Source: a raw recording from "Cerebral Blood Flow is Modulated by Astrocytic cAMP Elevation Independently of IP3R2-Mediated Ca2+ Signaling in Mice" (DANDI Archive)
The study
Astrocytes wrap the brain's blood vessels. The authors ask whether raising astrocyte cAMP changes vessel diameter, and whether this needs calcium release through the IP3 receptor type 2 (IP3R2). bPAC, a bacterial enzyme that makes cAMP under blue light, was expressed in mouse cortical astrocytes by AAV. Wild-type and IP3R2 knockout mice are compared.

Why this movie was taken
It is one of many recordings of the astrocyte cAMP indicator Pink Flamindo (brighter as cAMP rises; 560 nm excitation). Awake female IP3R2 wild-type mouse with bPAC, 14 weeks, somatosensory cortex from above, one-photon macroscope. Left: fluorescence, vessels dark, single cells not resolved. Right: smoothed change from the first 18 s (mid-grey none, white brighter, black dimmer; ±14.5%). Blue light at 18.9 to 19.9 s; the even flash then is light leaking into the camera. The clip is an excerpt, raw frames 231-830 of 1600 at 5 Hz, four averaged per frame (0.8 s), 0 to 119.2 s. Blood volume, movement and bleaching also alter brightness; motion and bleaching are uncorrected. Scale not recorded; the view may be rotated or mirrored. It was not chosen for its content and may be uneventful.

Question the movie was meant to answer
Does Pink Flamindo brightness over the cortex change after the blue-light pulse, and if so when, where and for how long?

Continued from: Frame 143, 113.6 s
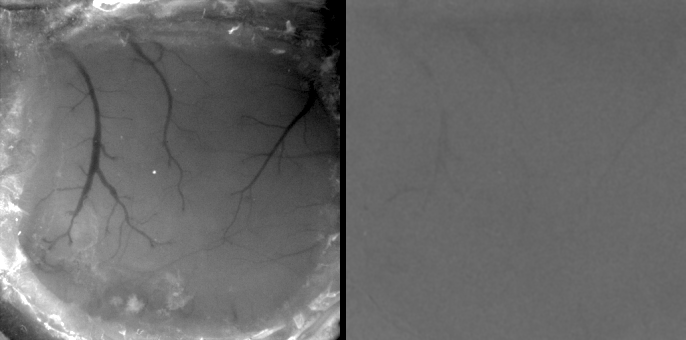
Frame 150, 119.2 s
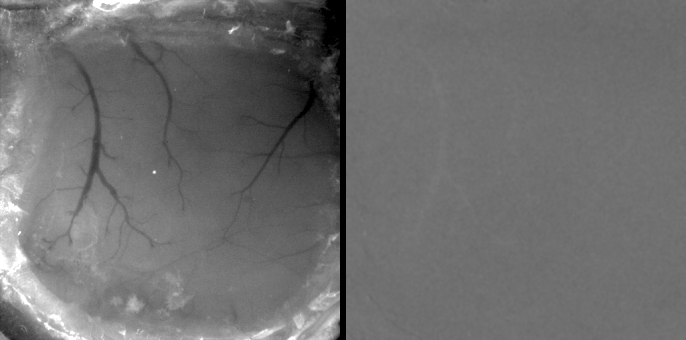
Blood in the large cortical vessels swings twice more, while astrocyte cAMP probably stays near rest to the end, 99 s after the pulse. The vessels darken at 114.4 s, lose nearly all contrast at 115.2 s, and are dark again at 116.8 to 117.6 s. By 118.4 s both daughter branches, and by 119.2 s all the large vessels, are faintly bright, so they probably hold less blood than baseline. Such quick reversals fit spontaneous tone or arousal changes, with movement contributing.

Cortex brightens with the last emptying but remains about 2% below baseline, as does the bone margin. Part of the dimming at 113.6 s was therefore reversible, and field-wide bleaching or drift may explain the remainder. No Pink Flamindo patch returns as blood masking falls.

Overall, the movie supports a local cAMP rise beside the daughter branches, visible from 20.0 s, greatest near 21.6 s, sustained to about 33 s, halved by 55 s and almost gone by 83 s. The vessels stayed darker than before the pulse from about 25 to 46 s and returned to their usual swings by about 65 s, so a mild dilation is possible but not established. This single wild-type recording cannot test whether IP3R2 is needed.

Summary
Cortical astrocytes wrap blood vessels with their endfeet. Here, blue light makes bPAC convert their ATP to cAMP, which Pink Flamindo reports and phosphodiesterases break down. Before the pulse, astrocytes showed no sustained cAMP rise, while the large vessels probably lost blood (0 to 3.2 s, with movement) and refilled. After the pulse, Pink Flamindo brightened most beside the daughter branches of the largest vessel, from 20.0 s. It was highest at 21.6 s, about 15% above baseline, held near 14 to 15% until about 33 s, fell to half by 55 s, and had almost merged with its surroundings by 83.2 s. This course fits bPAC activity outlasting the light, then slower cAMP clearance, with bleaching adding to the decline. Blood volume rose and fell repeatedly, masking or unmasking indicator signal within seconds; movement contributed. On top of these swings, the large vessels stayed darker than before the pulse from about 25 to 46 s and returned to their usual range by about 65 s, so a mild dilation is possible. At 87.2 s, apparent blood loss brightened the vessels but the patch did not return. By 119.2 s, the cortex and bone margin were slightly below baseline, probably partly through bleaching.

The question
Yes for brightness, probably for cAMP. Pink Flamindo brightens after the pulse, most beside the daughter branches and more weakly across much of the cortex. The rise is visible at 20.0 s, greatest near 21.6 s, halved about 35 s after the light and almost gone by 83 s, so it lasts about a minute; a faint excess between the other two large vessels lingers to about 95 s. Persistence in darkness argues against light leak or a purely brief photochemical effect, and in other work Pink Flamindo without bPAC responded little to blue light (PMC5544736). Onset is hidden by the flash (18.9 to 19.9 s); the change map saturates over the early peak, but the fluorescence does not. Blood, movement and bleaching blur the size and end of the response. Without a light-only control lacking bPAC, its cause remains probable. IP3R2 dependence cannot be judged from this one animal.

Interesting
1. The response is patchy, and cortex across an abrupt border, at first just as bright, falls sooner (from about 33 s; clear at 51.2 and 60.8 s). The border appears in the same place in another recording from this mouse, so movement does not make it. Astrocytes there may differ in bPAC expression or cAMP clearance, but altered overlying tissue is a strong alternative. Confidence in the border is high, in its cause low. Post-hoc histology, two-photon imaging and a cAMP-insensitive indicator would test this.

2. Large vessels repeatedly swing between apparent emptying and refilling, before and after the pulse. Arousal or spontaneous vasomotion could drive this. Confidence is moderate, because movement mixes in, and at 3.2, 20.8 and 88.0 s the margin outside the cortex brightens too. Pupil and locomotion tracking, motion correction and direct diameter measurement would help.

3. The large vessels stand out about 8 to 19% more darkly than before the pulse from 25 to 40 s, starting roughly 5 s after the light, and this fades as the Pink Flamindo signal does. Astrocyte cAMP might dilate them mildly. Brighter tissue can also deepen a vessel's shadow, and their apparent widths changed by only about 2%, near the noise. Similar darkening in a recording from an IP3R2 knockout mouse hints that IP3R2 is not essential, whatever the cause. Confidence in the darkening is moderate, in dilation low. Two-photon imaging of labelled plasma, with arteries and veins identified, would decide.

